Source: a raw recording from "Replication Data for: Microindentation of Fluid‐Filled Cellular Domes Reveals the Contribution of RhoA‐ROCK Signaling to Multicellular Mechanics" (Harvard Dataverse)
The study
The authors indent domes, places where a cultured cell monolayer lifts off the dish over fluid, with a micro-tensiometer to examine RhoA-ROCK signalling in multicellular mechanics. Cell type and species are not stated; a lab sheet suggests iPSC-derived choroid-plexus-like epithelium (inferred).

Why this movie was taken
It is part of a permeability assay with 4 kDa dextran. Nine fields were each recorded twice at '0hr' and twice at '2hr' of Rho activation, without an untreated time-matched control. This is field 5, last of four recordings, begun 183 min after the first baseline began, with higher detector gain and, in some fields, changed focus. The drug (probably Rho Activator II) has no recorded dose; dextran and drug addition times are unrecorded, and no stimulus is recorded during the movie. Top view, one live confocal plane, 4x/0.2 NA, 3.04 µm/pixel, field 3.1 mm wide; 15 frames, 86 s apart, 0 to 1198 s. Grey is 488 nm-excited fluorescence, inferred to be dextran; darker means less dye in the optical section. Cells are not labelled, domes are not annotated, and bright specks are unidentified and clipped. Binned 2x2; contrast is fixed within this movie, so brightness cannot be compared between movies.

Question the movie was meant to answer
Does the dextran distribution across the monolayer change during these 20 min, nominally 2 h into Rho activation, and if so where?

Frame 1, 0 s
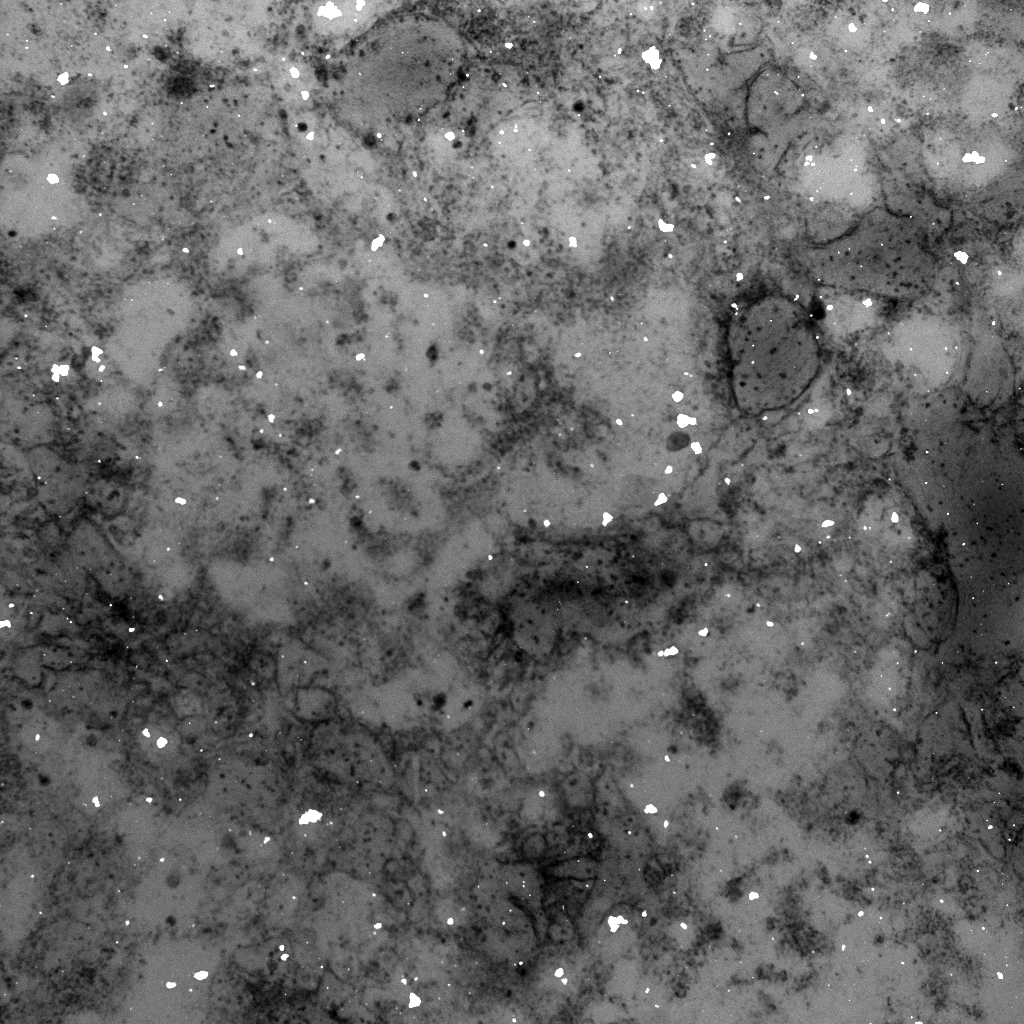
The system is an epithelial sheet, probably choroid-plexus-like, that separates the medium above from fluid trapped beneath it. In other dome-forming epithelia, cells pump ions toward their basal side, water follows, and tight junctions retain the fluid until the sheet lifts off the dish. RhoA acts through ROCK to raise myosin II tension on the cortex and junctions; too much can open the paracellular path. The 4 kDa dextran tests that path, since it crosses membranes poorly and should enter sealed fluid mainly between cells or through breaks.

At this nominal 2 h point the dye is already uneven. Cells and debris probably exclude it, giving the dark granular bands and thin folded lines, while smooth pale patches are dye-rich fluid in the section. An oval compartment about 300 µm wide, right of centre, has a dark rim around an intermediate interior, as expected if the plane cuts a dome wall and its lumen. The smooth, darker region at the right edge may be a larger, less permeated dome. The intermediate interiors could mean partial dextran entry, but the low-NA section also blends light from above and below. One frame cannot separate these, nor show whether the dye is still moving.

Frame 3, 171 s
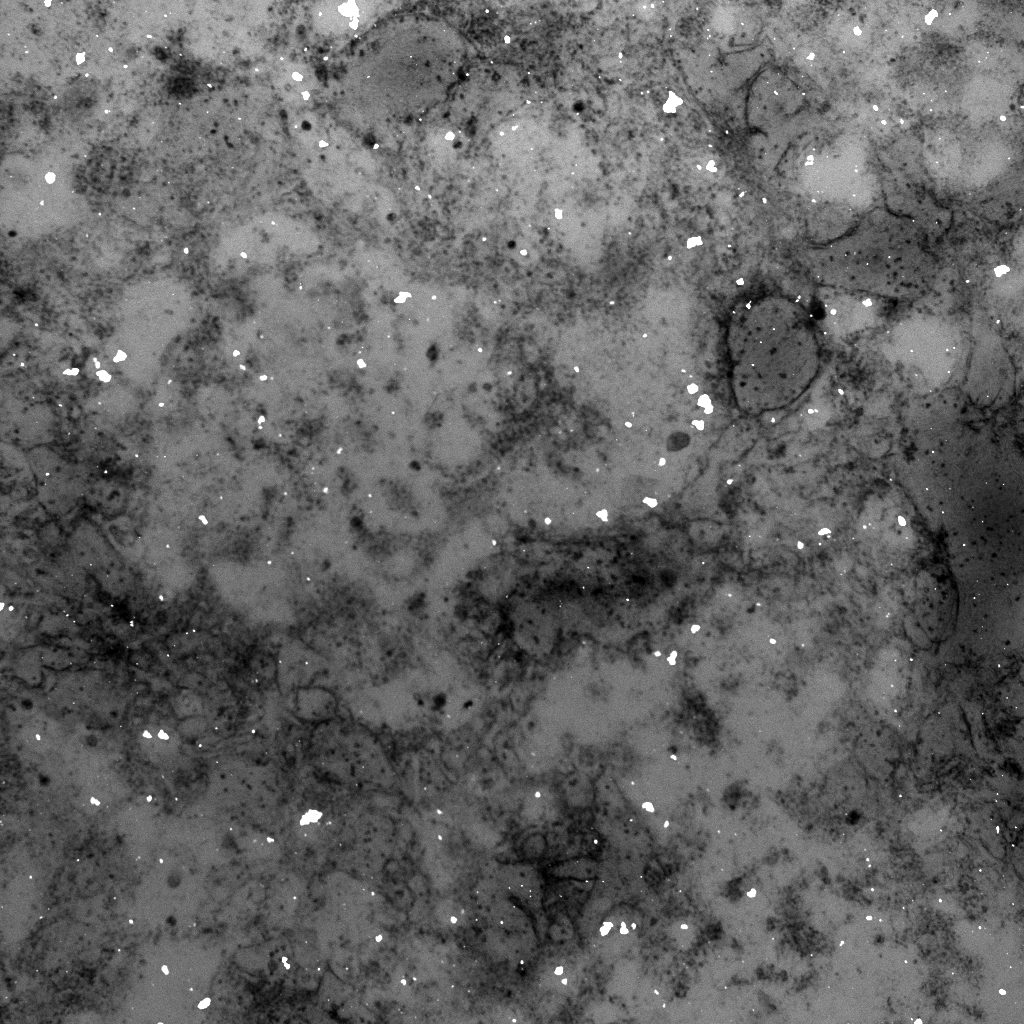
The barrier appears to be holding steady: neither the tissue nor the dextran pattern visibly reorganises over these three minutes. The oval compartment keeps its outline, dark rim and intermediate interior, and the large dim region at the right edge neither fills nor shrinks, so no dome collapses or ruptures here. Stillness is informative, because 4 kDa dextran diffuses at roughly 100 µm²/s in water and should cross a 300 µm pocket within minutes. If the oval's dimness is a true concentration difference, its wall must still restrict entry. If it instead comes from cells and out-of-focus layers displacing dye, the compartment could already be equilibrated and would look equally static.

What moves is loose material. Several bright clumps drift, some by 100 to 190 µm, while others and the dark granules inside the oval stay put. Clumps this large barely diffuse, so slow flow in the medium probably carries them, most likely thermal convection, which says nothing about leakage across the epithelium.

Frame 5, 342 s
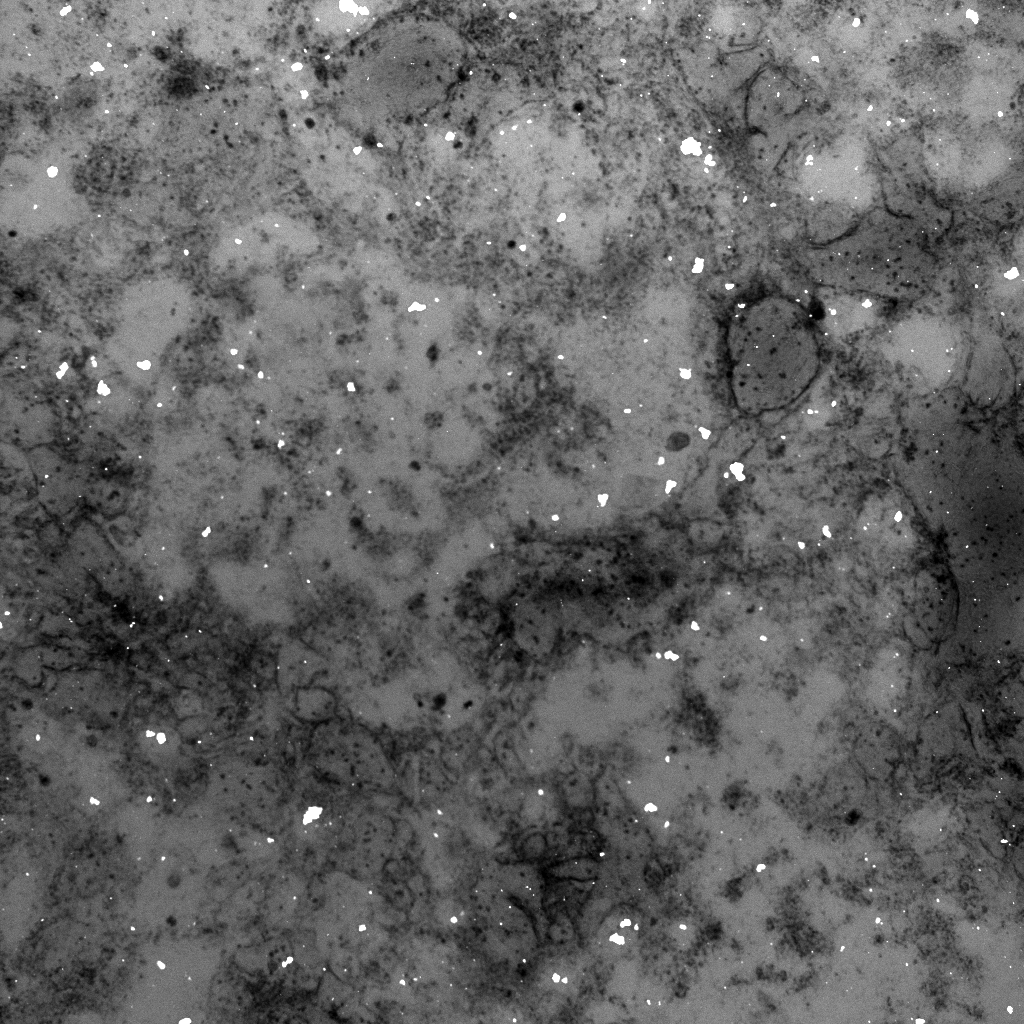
The epithelium and the dextran pattern stay as they were: no compartment forms, swells or empties over these three minutes. The oval keeps its size, rim and intermediate interior, and the large right-hand compartment stays dim, so dextran entry is not evident there. Steady ROCK-driven tension, or none, would look the same, because a dome whose tension balances its fluid pressure does not change shape.

A faint, straight-edged patch about 110 by 95 µm lies in the dye-rich area below and beside the oval, near a fixed dark body. It has kept the same place, size and contrast since 0 s. A blister being pumped up, or one leaking away, should change in outline or tone, so this is probably a stable feature such as a flat piece of cell sheet or debris displacing some dye. A mark bleached into free dextran should fade within minutes, so it would have to be bound to something solid to last.

Loose clumps continue to move by tens of micrometres, with no common direction. Some may rock on weak attachments while others ride local flow in the medium; neither reports on the barrier.

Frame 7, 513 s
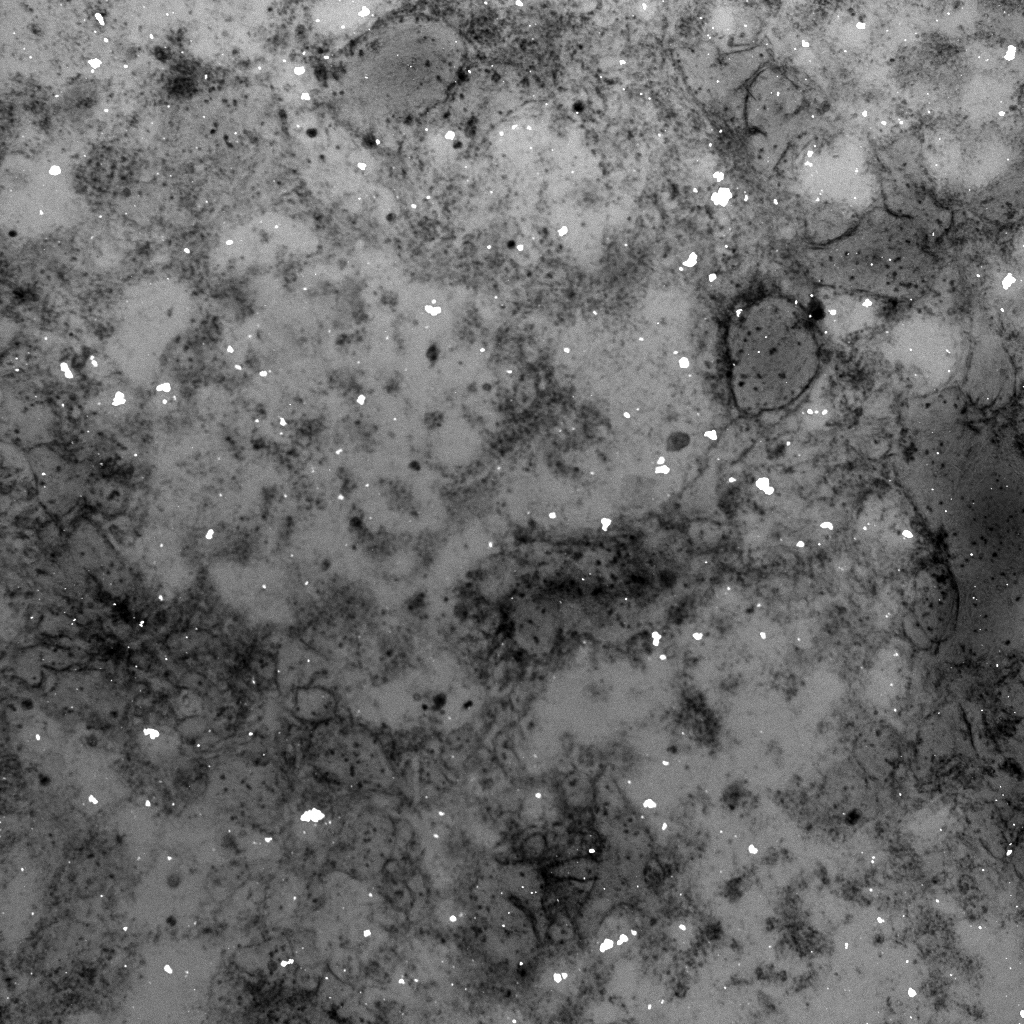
The barrier still shows no sign of giving way: the oval and the large right-hand compartment keep their outlines and stay dimmer than the pale fluid, so neither collapses or bursts. The whole field becomes about 4 to 5% brighter between 428 and 513 s, in pale fluid and dim compartments together. A simultaneous change everywhere is better explained by illumination, detection or haze than by dextran crossing the epithelium, so it should not be read as entry. Beyond that shift, the oval's interior gains only about 1%, too little to call a leak.

The faint straight-edged patch near the fixed dark body neither grows nor fades, again unlike a small blister that is filling or draining.

Loose clumps move at up to about 1 µm/s, and not all the same way, as circulating convection in the medium would carry them.

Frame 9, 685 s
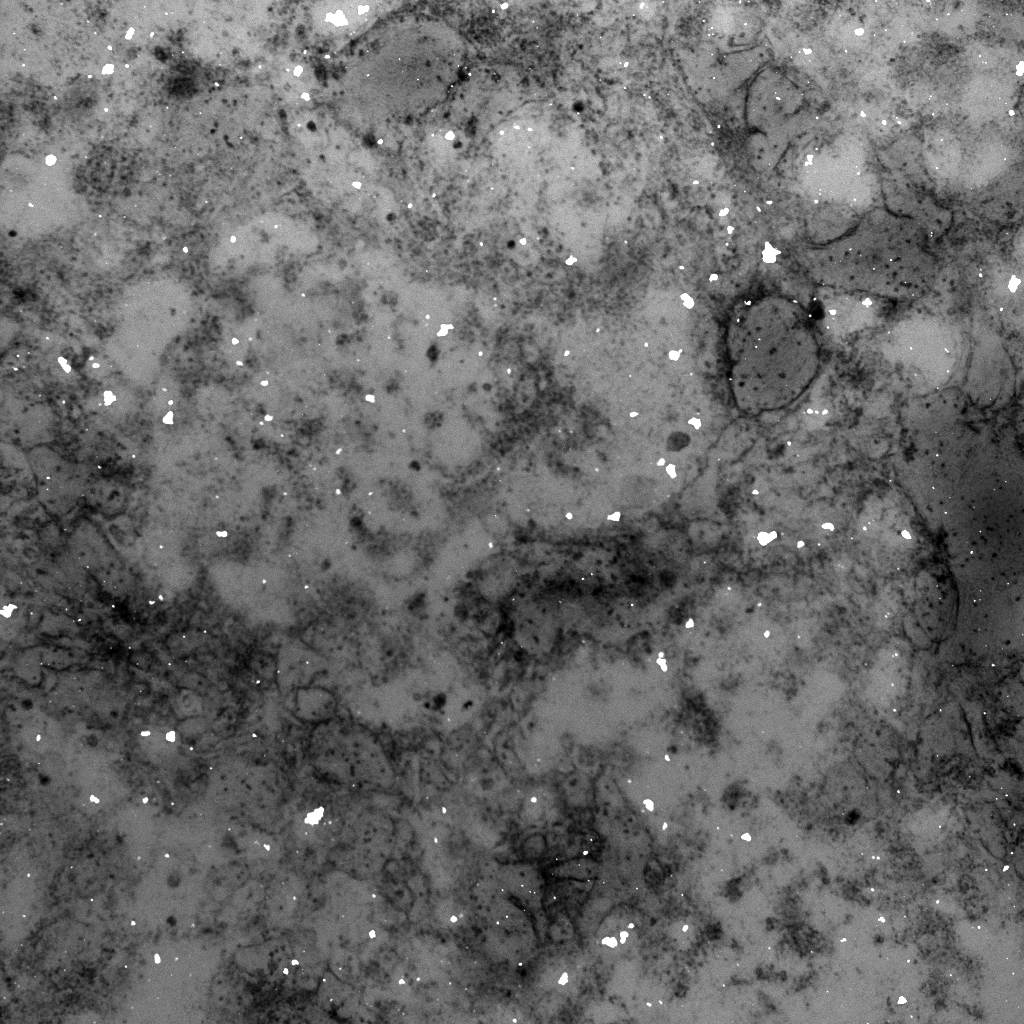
The barrier remains close to a steady state: the oval keeps its dark rim and intermediate interior, and the large right-hand compartment stays dim, with no visible filling, shrinkage or rupture. Relative to the rest of the field, the oval's tone is unchanged over these three minutes, so any dextran exchange across its wall is too slow to see here, or is already balanced. RhoA-driven tension may still be high, since cortical myosin can hold tension without changing a dome's outline.

The faint patch near the fixed dark body also stays as it was, so there is no sign of local pumping or drainage there.

One large clump near the oval moves about 70 µm, then about 175 µm toward the oval's rim, reaching roughly 2 µm/s while smaller neighbours lag behind. Flow probably caught it after it worked loose, without disturbing the tissue below.

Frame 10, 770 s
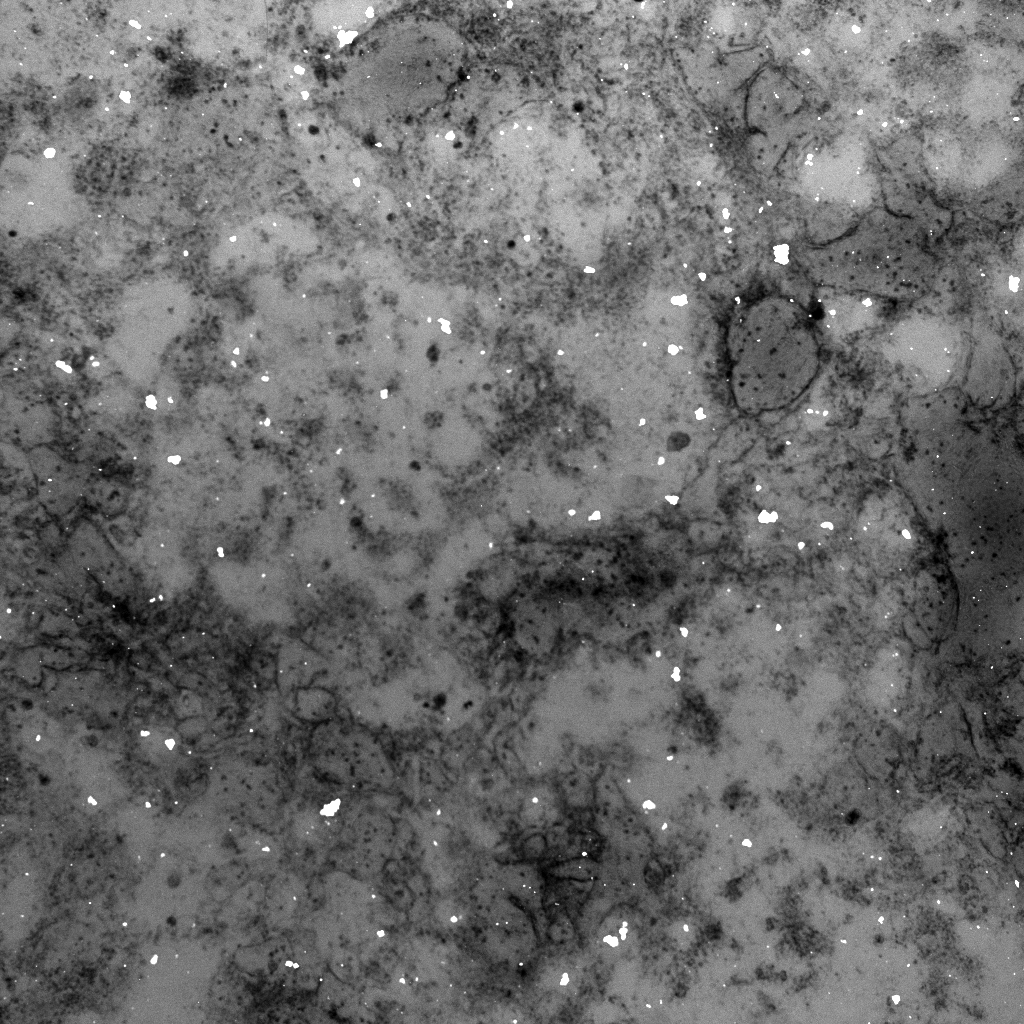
The epithelium holds its shape, and the dextran pattern shows no visible local change over these 86 s. The oval keeps its dark rim, its intermediate interior and the same arrangement of dark granules, so these are probably attached to cells or the wall rather than suspended in the flow. The large right-hand compartment stays dim. The whole field brightens by about 3%, compartments and pale fluid together, which is not a sign of dye crossing the sheet. A newly opened wide break should have let 4 kDa dextran spread inward visibly on this timescale, so none is evident; a slow paracellular leak could still go unseen. The faint patch near the fixed dark body is unchanged.

The large clump near the oval slows to about 0.4 µm/s, while clumps lower down move tens of micrometres in opposing directions. The medium is probably circulating locally, or flowing differently at different depths, above a stationary tissue. At the upper edge of the field, the margin of a sharp, dark body comes into view; nothing in the tissue beneath it changes.

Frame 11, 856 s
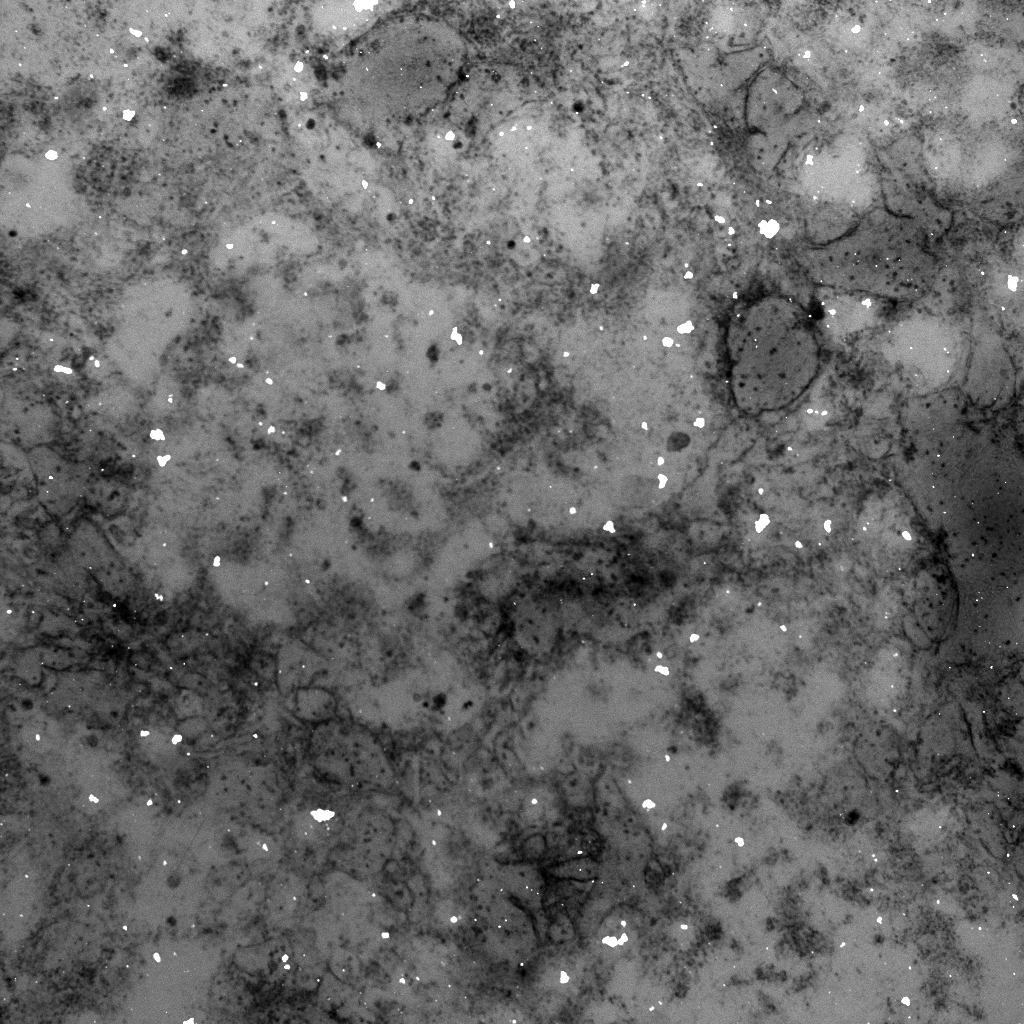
The epithelium is still near a steady state: no dome visibly swells or collapses over these 86 s. The oval keeps its dark rim and granule positions, and the large right-hand compartment stays dim. The oval's interior is not perfectly constant, however. Since the start it has become about 2% brighter than the field-wide drift explains, while the pale fluid on both sides has not. Free dextran could cross the oval in a minute or two, so if its dimness means less dye, the wall still restricts entry strongly and at most lets dye seep in. A slight change in the haze blended from above could produce the same small rise, so this does not prove a leak. Steady ROCK-driven tension, or none, would also fit.

The faint patch near the fixed dark body stays unchanged.

Loose clumps keep moving: one above the oval travels about 85 µm, while another to its side goes a similar distance in nearly the opposite direction, as in circulating medium. Far from the oval, one small dark, rounded body shifts about 25 µm, so it is probably a loosely held cell or clump; its similar neighbours stay put.

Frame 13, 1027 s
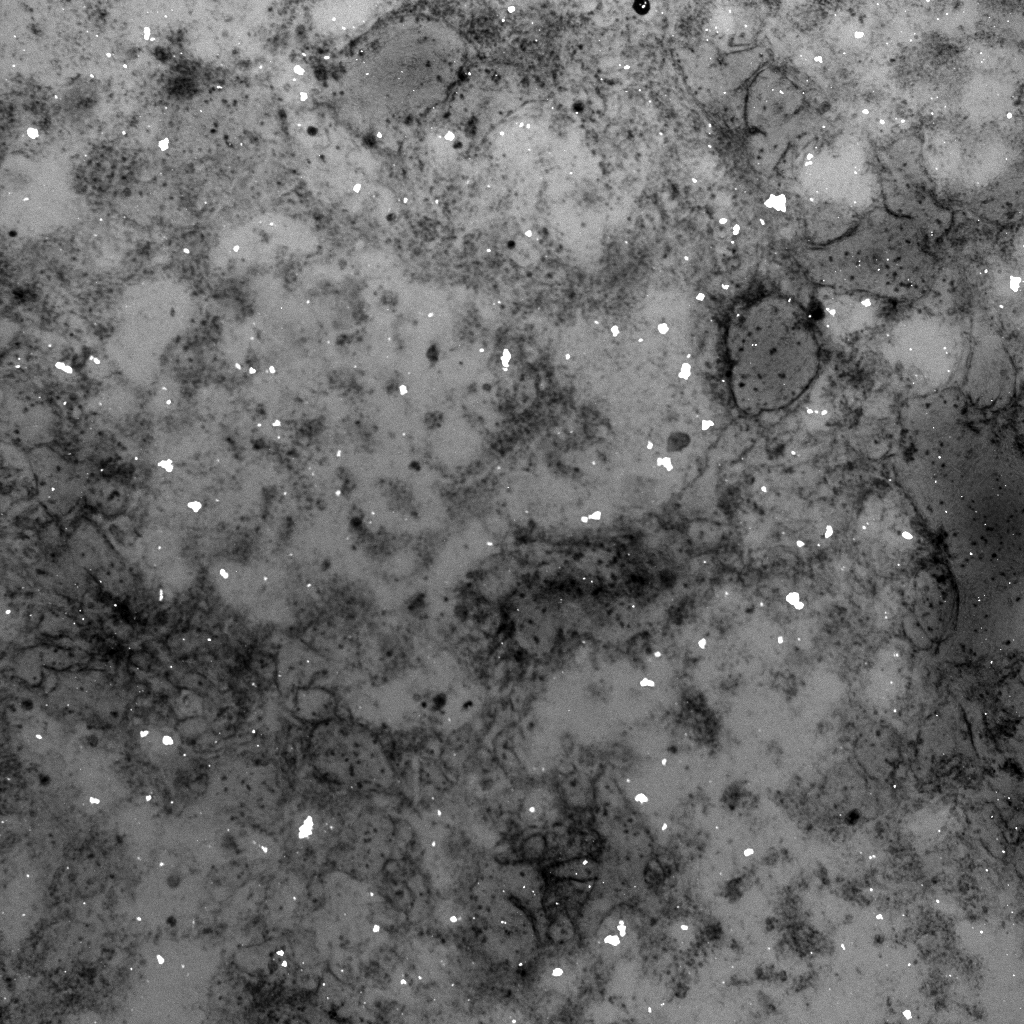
The epithelium remains mechanically steady, with no dome filling quickly, deflating or rupturing over these 171 s. The oval keeps its rim and granules, and the large right-hand compartment stays dim. The oval's interior continues a very slow rise, now nearly 3% beyond the field-wide drift since the start, without any step. A gradual change suits slow seepage of dextran between cells, or slowly changing haze above the plane, better than a new break. The faint patch near the fixed dark body is unchanged.

A sharp, dark round body about 50 µm wide, with a small bright centre, now stands at the upper edge of the field. A dark margin showed there at 770 s and had gone by 856 s; the body is in view by 941 s and unmoved at 1027 s. It is probably loose or floating, perhaps a shed cell cluster, droplet or small bubble; nothing around it suggests the sheet has torn.

Below the oval, a large clump stays nearly still until 941 s. It then appears to jump about 250 µm, near 3 µm/s, as if it broke a weak attachment and was carried off by the medium. The tissue around it does not move.

